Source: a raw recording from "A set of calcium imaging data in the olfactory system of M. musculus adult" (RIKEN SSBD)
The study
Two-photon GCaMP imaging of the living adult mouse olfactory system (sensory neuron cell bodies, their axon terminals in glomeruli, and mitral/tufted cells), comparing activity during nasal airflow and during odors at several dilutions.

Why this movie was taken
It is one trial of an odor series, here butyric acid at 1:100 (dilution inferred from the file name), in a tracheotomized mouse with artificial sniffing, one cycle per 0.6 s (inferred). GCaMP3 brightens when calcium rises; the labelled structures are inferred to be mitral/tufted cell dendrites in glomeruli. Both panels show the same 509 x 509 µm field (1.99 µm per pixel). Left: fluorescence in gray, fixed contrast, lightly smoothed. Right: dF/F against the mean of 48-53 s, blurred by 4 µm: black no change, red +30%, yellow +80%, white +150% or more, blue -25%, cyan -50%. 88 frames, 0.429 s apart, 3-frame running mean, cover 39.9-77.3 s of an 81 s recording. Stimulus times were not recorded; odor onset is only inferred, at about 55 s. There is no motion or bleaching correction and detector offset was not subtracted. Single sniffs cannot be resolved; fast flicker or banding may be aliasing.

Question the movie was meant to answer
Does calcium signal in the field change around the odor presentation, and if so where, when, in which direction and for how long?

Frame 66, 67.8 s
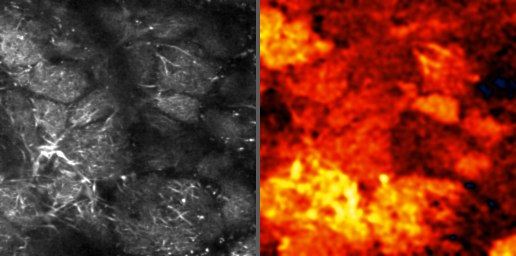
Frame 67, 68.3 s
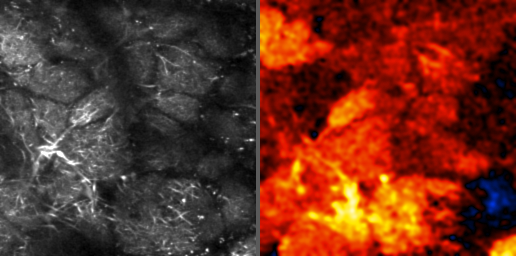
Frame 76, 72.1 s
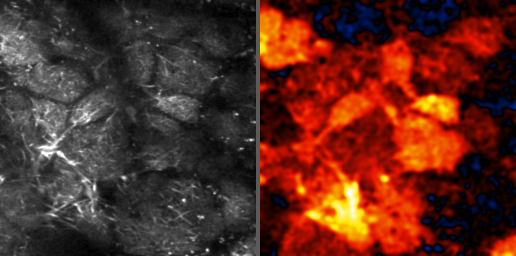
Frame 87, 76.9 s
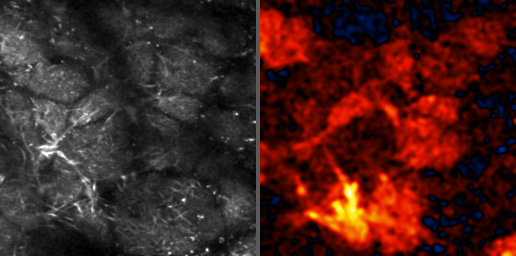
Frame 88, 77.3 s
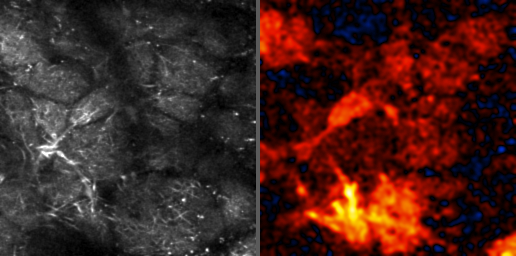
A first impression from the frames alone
Thick dendrites outlast and outshine the tuft they adjoin. Seen: during the odor the glomerulus below the cluster and the dendrites beside it are both very bright. From 68.3 s its neuropil empties and leaves a sharply drawn branching set of dendrites, which peaks near 69 s and is still near +100% at 77.3 s (value from notes). Because the dendrites peak after the neuropil has fallen, slow decay of the odor signal alone does not explain it. Inference: the branching set may belong to another glomerulus's cells, or principal cells may keep firing after synaptic input to the tuft has ended. Slow calcium clearance in thick dendrites could prolong it.

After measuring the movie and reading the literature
Dendrites brighten again when the odor stops
When a strong odor ended, one bundle of nerve-cell branches in a mouse's olfactory bulb brightened again in 3 of 3 trials while the round tuft beside it went dark, probably because the bundle belongs to a neighbouring tuft, though no branch was traced.

What could not be tested comes first. No z-stack, labelled cell, blank trial, flow or valve trace came with these movies, so the parent cells of the dendrites and the cause of their signal are not established. All data are three trials of one odor in one field of one animal.

Mitral and tufted cells each send a thick dendrite into one glomerulus, so a dendrite and its own tuft should largely share a time course (established knowledge). The first reader saw dendrites staying bright after the tuft beside them went dark. That holds in 3 of 3 trials. In movie 9 the tuft falls from +181% late in the odor to +37% at 68.7 s, while the dendrite mask dips and returns to +165%.

A vertical bundle within the mask rises at odor end by 0.55-0.59 dF/F, using masks drawn on the other trials and without saturated pixels. Its peak exceeds late odor in 3 of 3 trials, but exceeds the highest odor value in only 2 of 3. The oblique branch on the tuft's border falls and partly recovers, as a mixture of tuft and bundle would.

Processing is unlikely to create this. A 3-frame running mean and smoothing can delay or blur a rise but not make one; drift is at most 0.2 pixel in plane. Haze changes the look of the dendrites, not the rise. Axial motion was not measured directly.

Slow clearance cannot give a rise, and three other thick-dendrite groups show almost none, though one still held 63% of its late-odor level at 69.6 s in trial 7.

A different parent glomerulus is the best supported reading. After 65.7 s the bundle tracks the fan below it (r 0.94-0.98), not the bordering tuft (0.16-0.33); at most 2 of 1344 distant boxes match as well. Against it, bundle and fan agree poorly during the odor in 2 of 3 trials (r -0.10, 0.37; 0.80 in the third), and the fan's step fades by 18-25 pixels, so the fan may be blurred dendrites.

The tuft itself has a small second rise near 70 s. I first put this down to spill from the bundle; distant tufts do the same, so that is withdrawn. Other measured tufts hardly rise. Five distant regions step up at odor end, but they follow the bundle unevenly (r 0.24-0.90), and one odor-on tuft falls only slightly (0.13-0.34). Rebound, airflow, returning odor or sensory input could each be the cause.

The source paper was not readable. The nearest paper opened, PMC3578271, reports OFF responses in juxtaglomerular cells and glomerular regions, and rebound. What remains new is one odor-excited dendrite bundle stepping up against a collapsing tuft: a small, reproducible case of a known kind.

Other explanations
1. Slow clearance in thick dendrites, no new activity (5% as full account). Against: Dv rises in 3 of 3 trials; three thick-dendrite controls fall to 8-63% of late-odor level at 69.6 s with rises of 0-0.08. The 63% value (ctlB, trial 7) shows that some thick dendrites do fall slowly. Clearance may prolong the tail.
2. Cells of the bordering glomerulus fire on after their tuft loses input (20%). Against: G-side pixels a few px away step down. For: Dv is odor-excited, and the fan is not proven to be a tuft.
3. A field-wide second wave near 70 s. Seen: after 68-69 s G rises by 0.20-0.29, and so do odor-on tufts far from Dv (three by 0.23-0.51, one at (180,103) by 0.65-1.05), in 3 of 3 trials; L, upper-right and hub tufts hardly rise (0-0.07). So spill from Dv cannot be the general reason for G's bump. It could contribute to the bundle's plateau, but Dv peaks at 68.7-69.1 s, one to four frames before most of these, close to the smoothing limit.
4. Airflow step at valve closure, or a brief return of odor (25% as cause). Not testable: no flow, valve or odor trace.
5. Offset in sensory input, or release from antagonism or depolarization block (25% as cause). Not testable without sensory-neuron imaging here.
6. Rebound or release from bulb inhibition (about 40% as cause). Not testable here.
7. Haze, saturation or motion (3%). Haze loss cannot raise raw Dv; saturated pixels removed; in-plane drift small. Axial motion was not measured directly; contrast of bright puncta elsewhere changed by up to about 20% in trial 7 and less than 10% in the others, which could be activity or focus.
Causes 4-6 do not compete with the anatomical question.

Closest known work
Nearest: PMC3578271 (opened, passages). Mouse bulb in vivo; juxtaglomerular cells and glomerular regions with OFF responses (2% of 91 responding glomerular regions, 3% of cells), locked to offset when stimulus length was varied; rebound firing in 4 of 7 odor-inhibited neurons. Same: excitation at odor end, including glomerular level. Left as new here: a mitral/tufted dendrite bundle (labelling inferred) that is also odor-excited and steps up while the tuft it borders collapses, in one animal.
PMC3610170 (opened, passages): mitral/tufted GCaMP2 imaging; apparent offset responses in awake mice come from sniff bursts. Differs: sniffing here is artificial (inferred).
PMC8059884 (opened, passages): glutamate input onto mitral/tufted tufts includes prolonged signals returning slowly after odor end. No step up at offset in the passages read.
PMC8127944 (opened, passages): extends the window 1 s after the plume because rebound in tufted cells is known; does not analyse it.
PMC5719977 (opened, passages): Thy1-GCaMP3 mitral cell bodies on continuous backgrounds; no offset dendrite result in the passages read.
PMC8275716 and PMC8578712 (opened, passages): calcium outlasts electrical responses in mitral/tufted photometry; glutamate drive methods. Neither shows this.
PMC4219419, PMC11908152, PMC6597857, PMC10157098 (opened, word searches gave no match).
PMC6325062 (not opened; abstract opening): mitral primary dendrites connect to nearest neighbouring glomeruli; anatomy only.
Patterson et al. 2013 on post-odor 'afterimage' activity (from memory) was searched for and not found.

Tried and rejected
Slow decay alone: rejected by the rise and by three thick-dendrite controls. Haze: four subtraction factors; raw Dv still rises. Saturation and ROI selection: leave-one-out masks without saturated pixels; the rise stays and grows (a check was a failed script). Spill from Dv as the explanation of G's bump near 70 s: withdrawn, because tufts far from Dv do the same. Agreement of Dv and fan during the odor: tested, not found consistently. The dendrites as a single set: replaced by two components. A continuous bright line from the thick-dendrite cluster toward the bundle is visible, but the stretch masked as 'trunk' rises by only 0-0.04 and ends at +24 to +28%, so it does not show a link. Order finer than about 1 s is not claimed (0.43 s frames, 3-frame mean).

